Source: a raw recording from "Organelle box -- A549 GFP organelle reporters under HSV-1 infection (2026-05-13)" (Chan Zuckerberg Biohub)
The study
Live A549 human lung adenocarcinoma cells, each well carrying one GFP-tagged organelle marker, are left uninfected or infected with mCherry-tagged herpes simplex virus 1 (HSV-1) at MOI 3 and imaged on a spinning-disk confocal.

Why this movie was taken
It is one of 16 infected fields with this marker (well B2); 9 uninfected fields (well A2) are the control. The collection records organelles during infection; this field was not chosen for what it shows. Four panels of one field: top left, GFP-GOLGA2 (Golgi apparatus), maximum projection that may not span the whole cell depth; top right, label-free phase reconstructed from brightfield, one plane; bottom left, viral mCherry, which fills infected cells, one plane; bottom right, Hoechst (DNA), one plane. Eight frames, at 0, 3, 6, 9, 12, 15, 18 and 21 h after virus was added; 0.352 µm per pixel. Contrast is fixed, gamma 0.7; the brightest parts can saturate. Bleaching, drift and focus are uncorrected. Cells can move, divide or detach unseen between frames. Fields of one well may overlap and are not independent replicates.

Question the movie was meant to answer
Do the Golgi marker, cell shape, nuclei and viral mCherry signal change over 21 h after virus addition, and if so when and in which cells?

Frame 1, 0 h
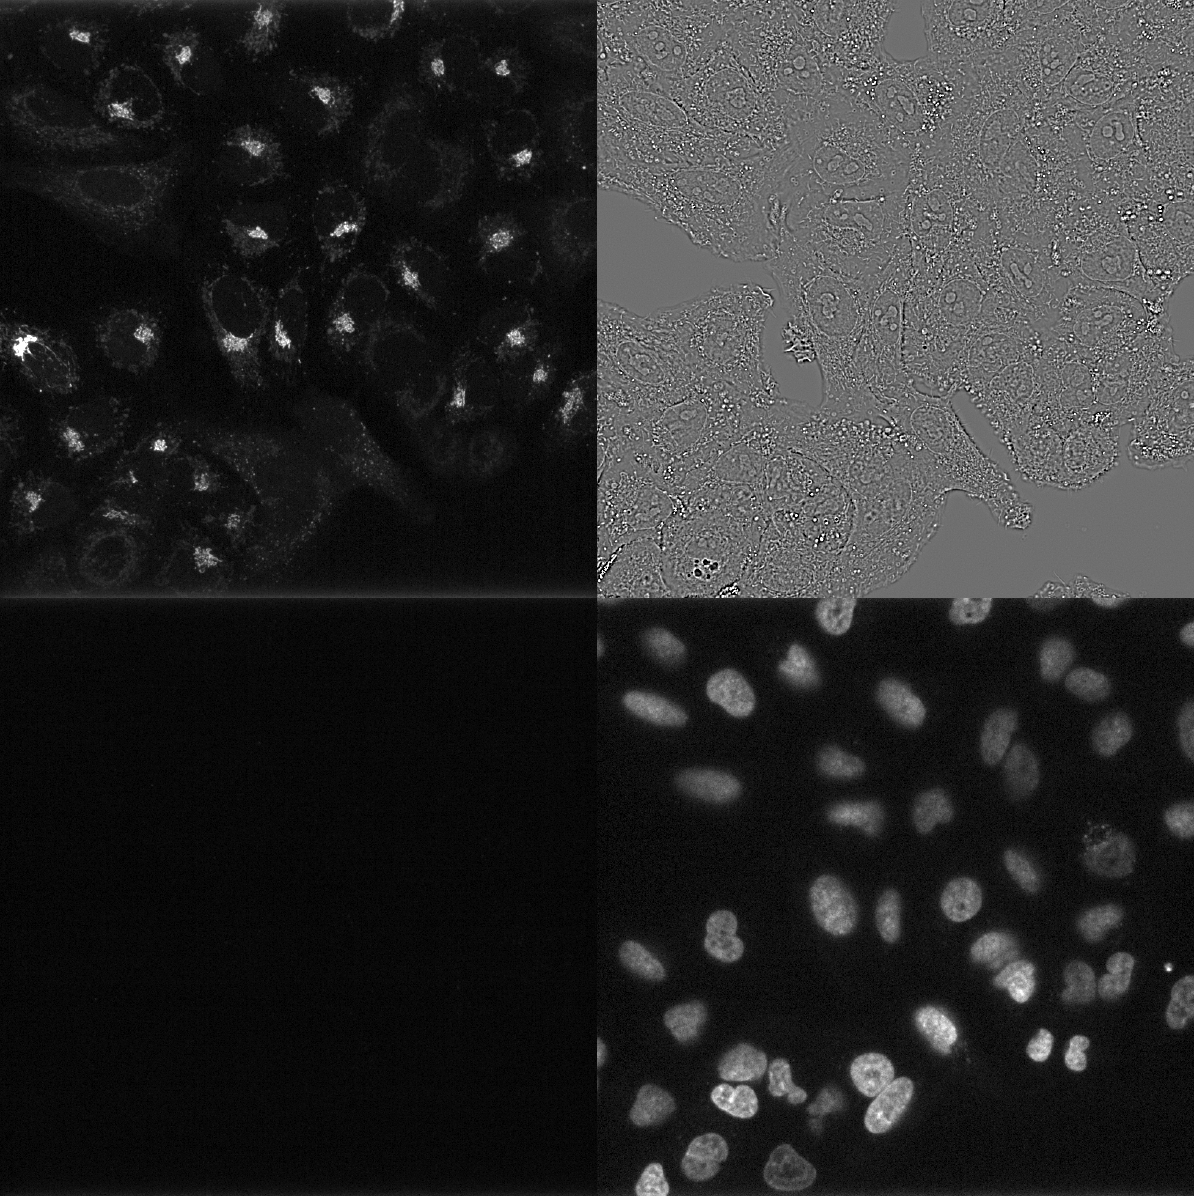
These A549 cells are epithelial tumour cells growing as a flat sheet with gaps. The GFP marks GOLGA2 (GM130), a cis-Golgi matrix protein that helps tether incoming vesicles and link stacks into a ribbon. Dynein normally gathers that ribbon along microtubules near the centrosome, and most cells here show the result: one compact GOLGA2 patch beside the nucleus. A few broad cells, notably near the lower gap, have only weak, scattered signal, so marker level and Golgi layout vary before any viral effect could have developed.

HSV-1 is known to fuse with the cell, send its capsid along microtubules to the nucleus, and express genes in waves while replicating its DNA there. New capsids later acquire their final envelope from trans-Golgi or endosomal membranes, and in other cell types the Golgi fragments late in infection. The experiment asks whether that happens here, and in which cells.

At this point no cell has detectable viral mCherry, as expected when virus has only just been added and the reporter has yet to be made; this cannot tell us which cells will be infected. The cells are spread and attached, with nucleoli visible in phase. Hoechst shows mostly oval interphase nuclei, though several are lobed or indented, so irregular nuclear shape alone will not indicate infection.

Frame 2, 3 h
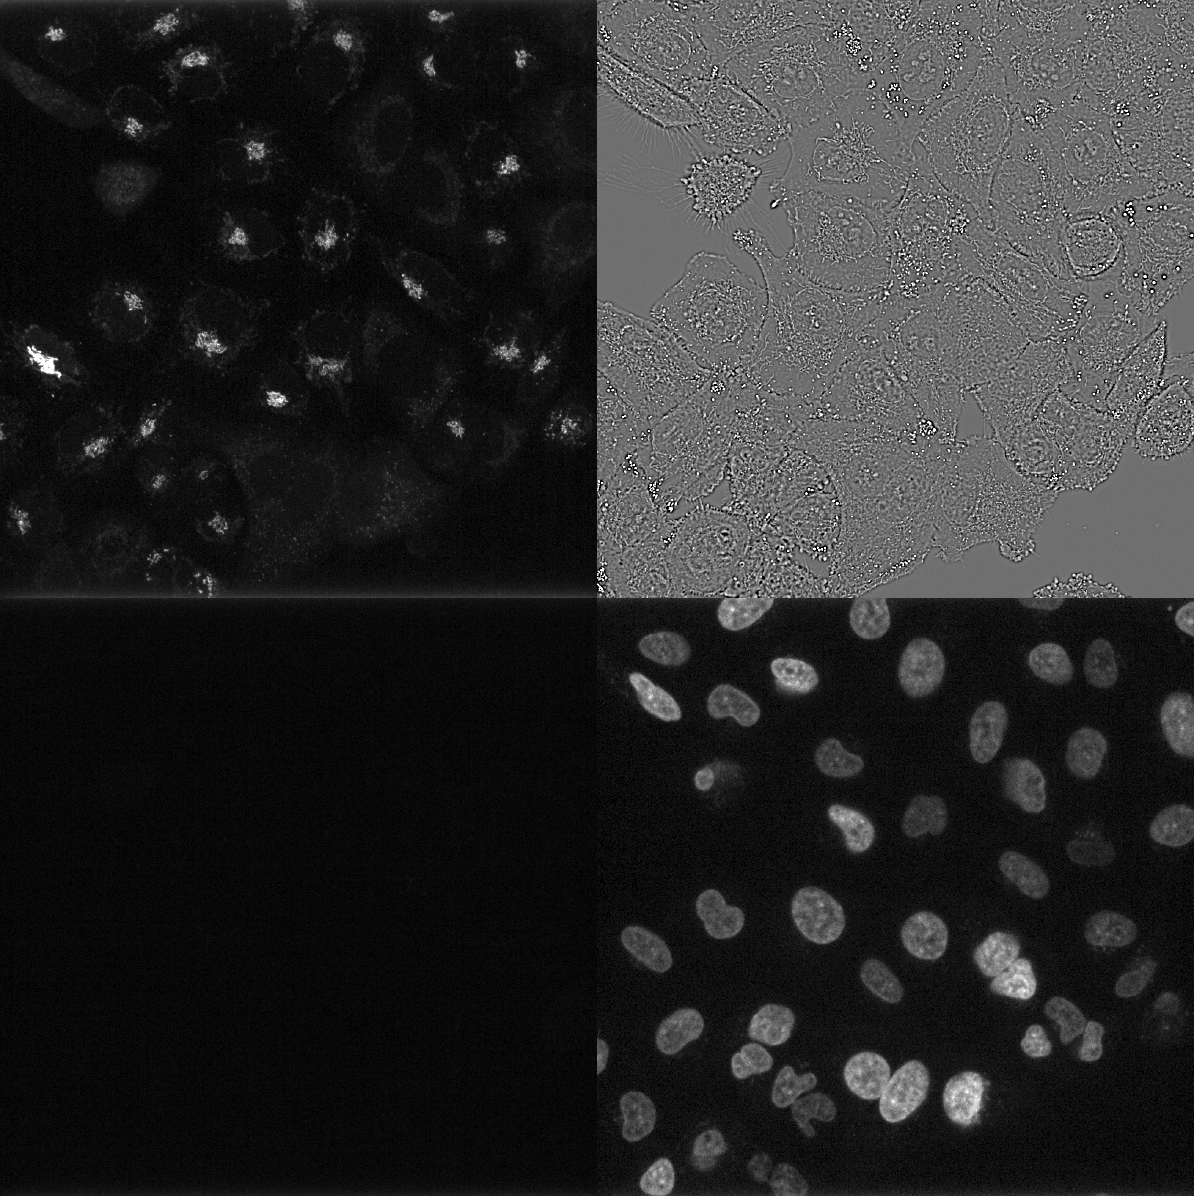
The sheet as a whole still looks uninfected at 3 h, but the first infected cells may already be showing themselves. Most cells keep one compact GOLGA2 patch beside the nucleus. Viral mCherry is at the limit of detection: a trace just above background fills a rounded cell at the right edge, and a weaker one fills the rounded cell at the left-hand gap. Nuclei show no consistent change; their crisper chromatin texture probably reflects better focus.

Shape changes first in scattered cells. At the left-hand gap two broad, weak-GOLGA2 cells have pulled in. One is now slender; the other is rounded and blebbed, with diffuse GFP and a small, bright Hoechst body in place of its long nucleus. In one plane that body may be only the slice of a nucleus lifted by rounding, so it does not establish chromatin condensation or death. Fine retraction fibres mark the former attachments. At the right edge, the mCherry-trace cell is also rounded and its GOLGA2 patch has already loosened into grains; two nearby cells have rounded or tapered with their Golgi still compact. Very early viral gene expression could be weakening adhesion in these cells, though a trace this faint leaves stress or spontaneous rounding possible. Elsewhere, cells remain motile: the tapered cell at the lower gap has spread into a broad edge.

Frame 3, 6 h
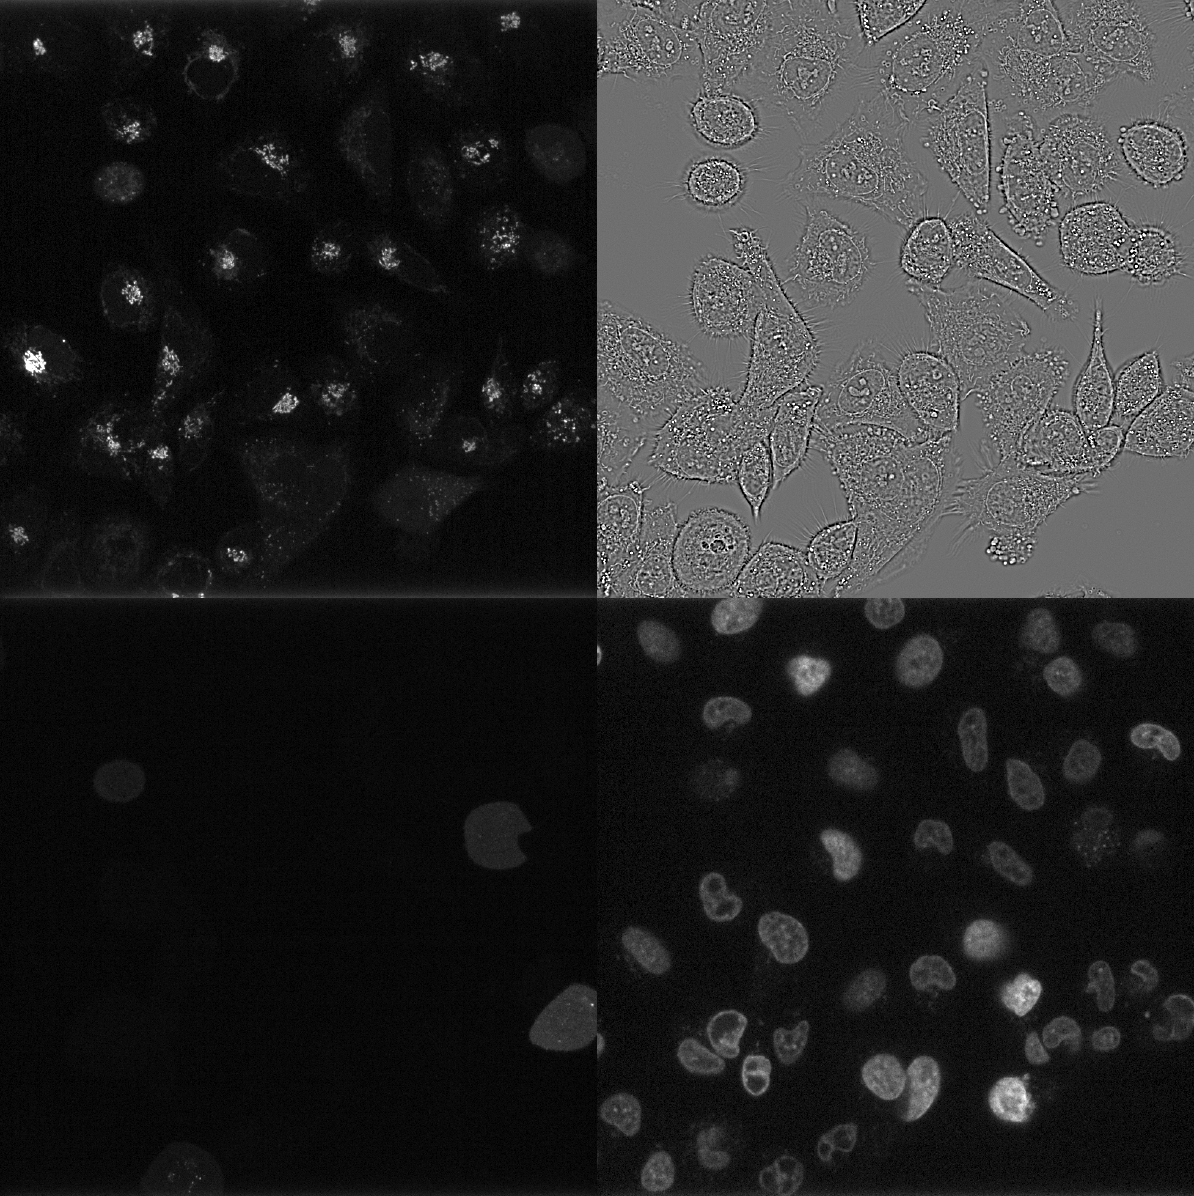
Infection is now openly reprogramming the sheet: viral mCherry is plain in about four cells and faintly above background in roughly nine more. One of the plain ones is the rounded cell at the left-hand gap, intact and with smoother edges, so it is an early-responding infected cell.

Many cells have pulled apart and rounded or tapered, leaving retraction fibres; cell-free area has doubled, from about 11% at 3 h to 23%. Uninfected fields close their gaps over the same hours, so this retraction accompanies infection rather than imaging alone, probably through weakened adhesion and cytoskeletal remodelling. Several nuclei now have a Hoechst-bright rim around dark interior zones, and most of these belong to cells with plain or faint mCherry. This fits HSV-1 replication compartments pushing host chromatin outward, as reported in Vero cells from about 4 h [PMC6832731], although enlarged nucleoli or focus could contribute in some.

Golgi changes vary. In the notched mCherry-positive cell near the right edge, the small GOLGA2 patch has become scattered puncta, whereas the positive cell below it already had scattered Golgi at 3 h. Many retracting cells keep compact Golgi, so shape change does not require dispersal.

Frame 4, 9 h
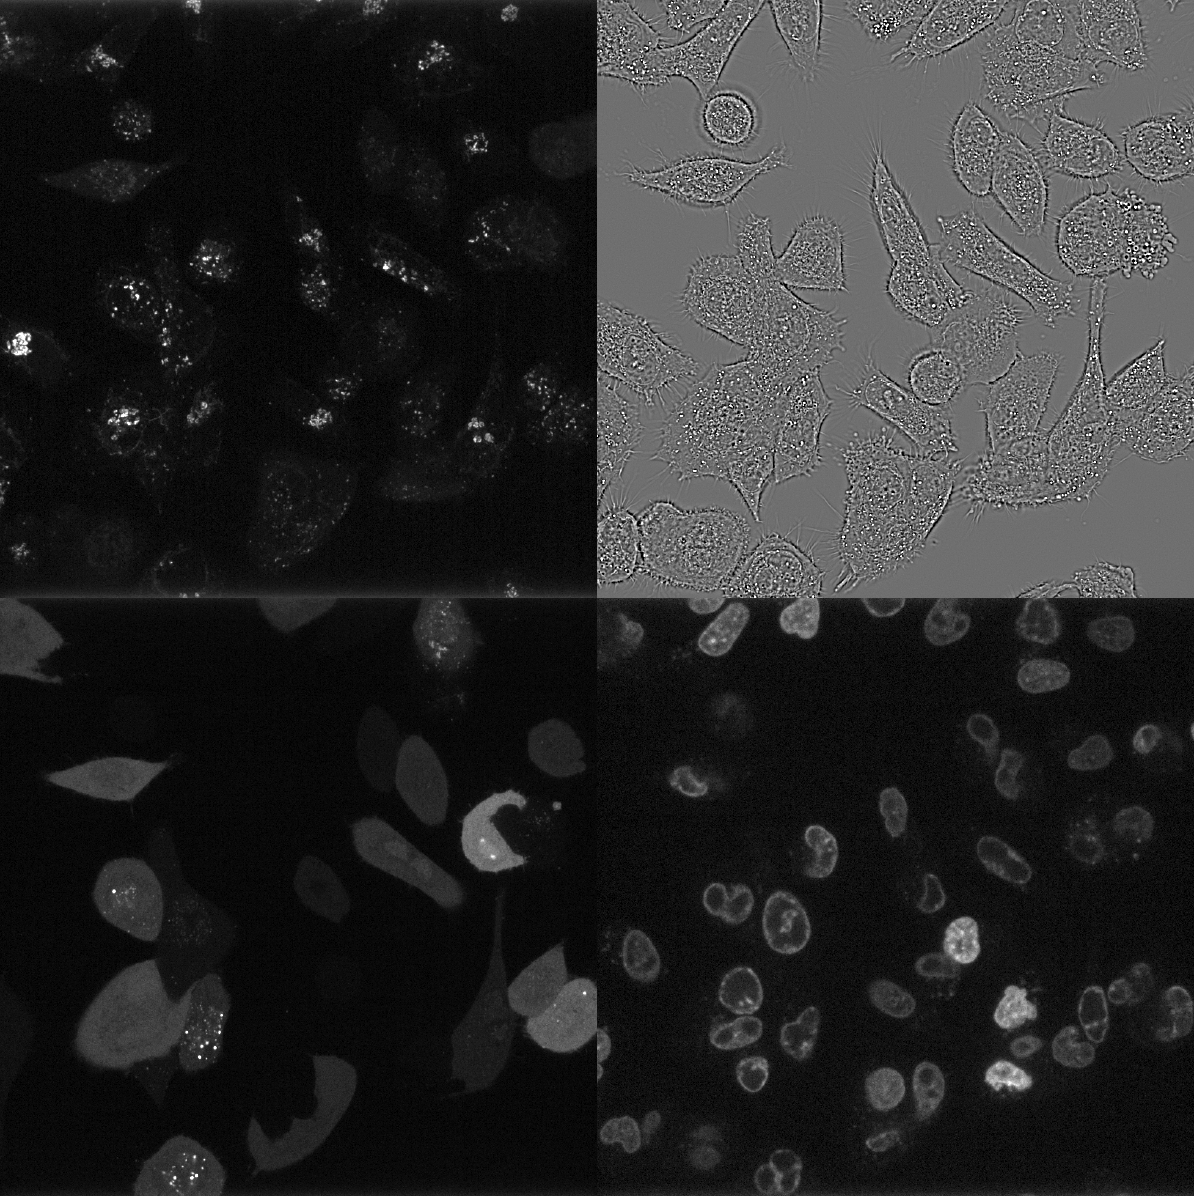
Viral gene expression has spread through the sheet: detectable mCherry rises to more than twenty cells, including those that were only faint at 6 h. Cells exposed together report unevenly, probably reflecting differences in viral dose and cell state; onset in other cells also varies by more than 3 h [PMC5671993]. Some positive cells now contain bright mCherry puncta. In at least two, beside and below the left-hand gap, many lie inside the Hoechst outline, so they are nuclear concentrations of reporter rather than endosomal.

The nuclei strengthen the replication-compartment interpretation: more have thin Hoechst rims around dark interiors, as though chromatin has been pushed outward. In the lower pair of adjoining nuclei, the one within the mCherry-positive crescent has become rimmed, while its neighbour, outside that signal, remains evenly stained.

Fusion may already have begun. The same crescent now also surrounds the nucleus of a small cell that stood apart at 6 h, with no mCherry border between them, and the tapered cell at the right encloses at least two nuclei where separate outlines stood before.

GOLGA2 patches are breaking into clumps or stretching along the cell in several positive cells, so the ribbon is probably losing its links or centrosomal anchoring. The brightest Golgi near the left edge stays compact in a cell without detectable mCherry. The rounded cell at the left-hand gap has respread into a spindle, so rounding can be reversible here.

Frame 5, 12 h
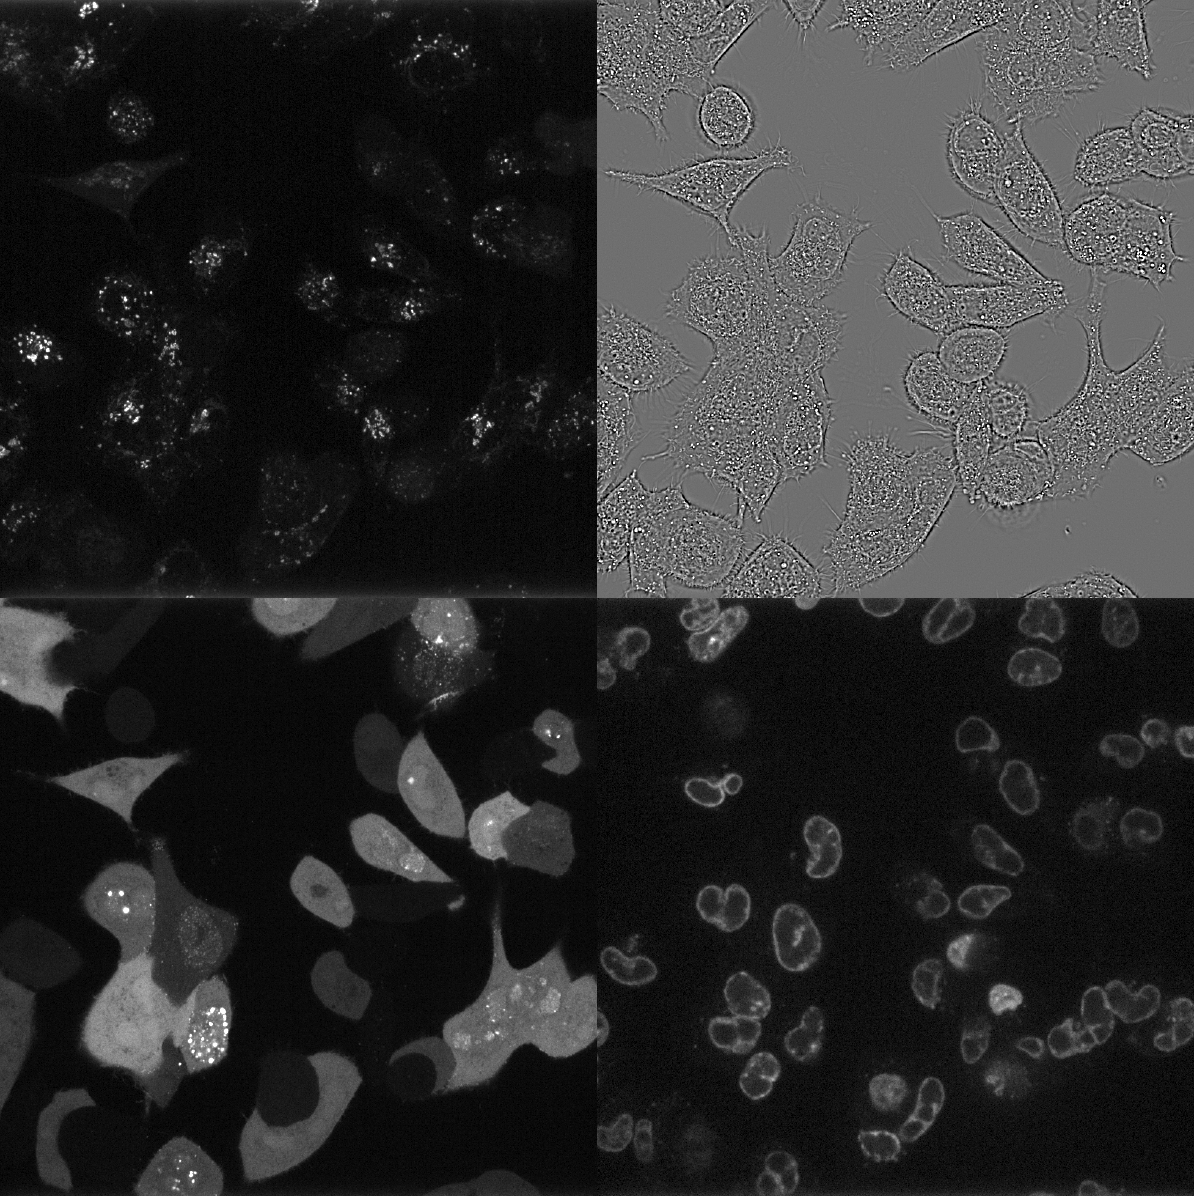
Infection now dominates the sheet. Roughly thirty cells or cell portions have plain mCherry, nearly all the rest are at least faintly positive, and most cells positive at 9 h are brighter, consistent with reporter still accumulating. Thin Hoechst rims around dark interiors now prevail, as expected if replication compartments keep growing. A few very bright, unrimmed nuclei remain in rounded cells of the central cluster, where mCherry is barely above background; these may be stalled, late or dying.

At the right, the tapered cell and its immediate neighbour, which differed about twofold in displayed mCherry at 9 h, now form one even body with no step between them, and their nuclei have drawn together. This suggests cell fusion: HSV-1 glycoproteins in the plasma membrane can merge neighbours and mix their cytoplasm. The outermost cell has a similar brightness, but its nucleus and GOLGA2 puncta stay apart, so matching brightness alone does not show that it has joined. Inside the merged cells, the brightest mCherry patches sit within the Hoechst-dark interiors, so reporter is also concentrating in the nuclei.

The Golgi is dispersing further. The compact GOLGA2 patch near the left edge has broken into clustered puncta as that cell becomes weakly mCherry-positive, so fragmentation can accompany even low reporter expression.

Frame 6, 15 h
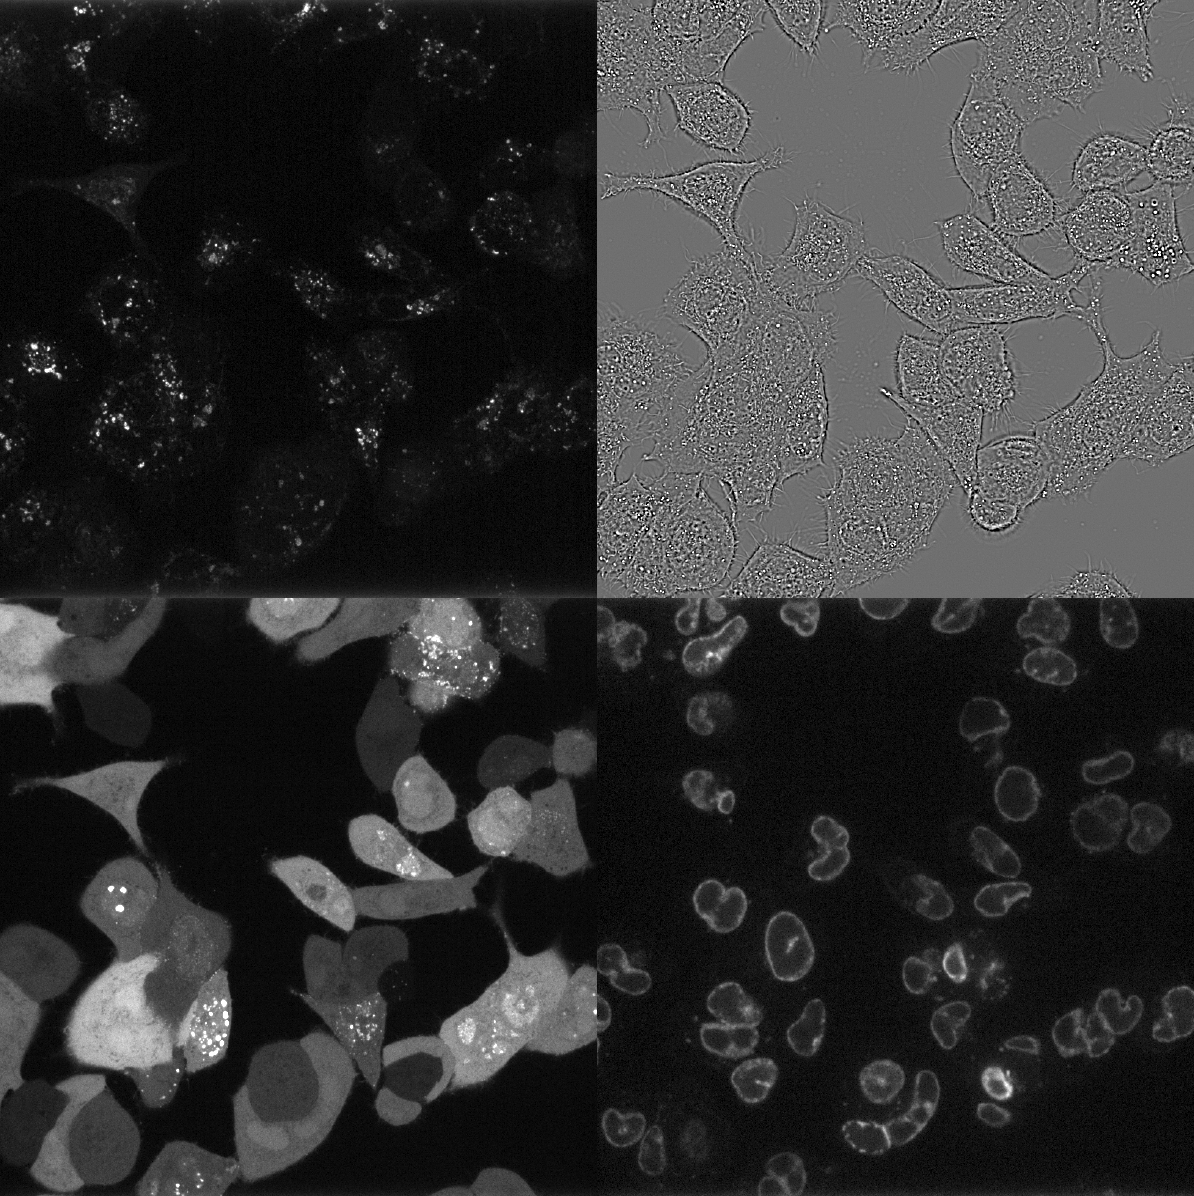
Late-reporting cells are catching up, and nearly every cell in the field now expresses the reporter. In the central cluster, only one cell was clearly mCherry-positive at 12 h; now its neighbours are too, and one has respread into a triangle. They were therefore delayed rather than uninfected or permanently stalled, through lower dose, slower replication or secondary infection. Two very bright, compact nuclei, one in the cluster and one in the dim cell below it, and scattered Hoechst fragments persist, so some cells may be dying.

In the lower adjoining pair, the nucleus that was evenly stained now has a rim and darker interior as its cell's weak mCherry rises, linking chromatin displacement to infection progress.

At the right, a clear step in mCherry separates the outermost cell from the merged body beside it, so the probable syncytium does not include it. GOLGA2 puncta spread more widely through that syncytium, while the left-edge cell's puncta drift apart but stay near the nucleus. Elsewhere too, sharp mCherry differences persist between touching cells, so contact alone has not mixed their cytoplasm. Bright reporter puncta have multiplied in the upper-right group. Some lie over a nucleus, others in the cytoplasm, so they are probably of more than one kind; the cytoplasmic ones could be reporter collecting in lysosomes, where mCherry survives acid and proteases.

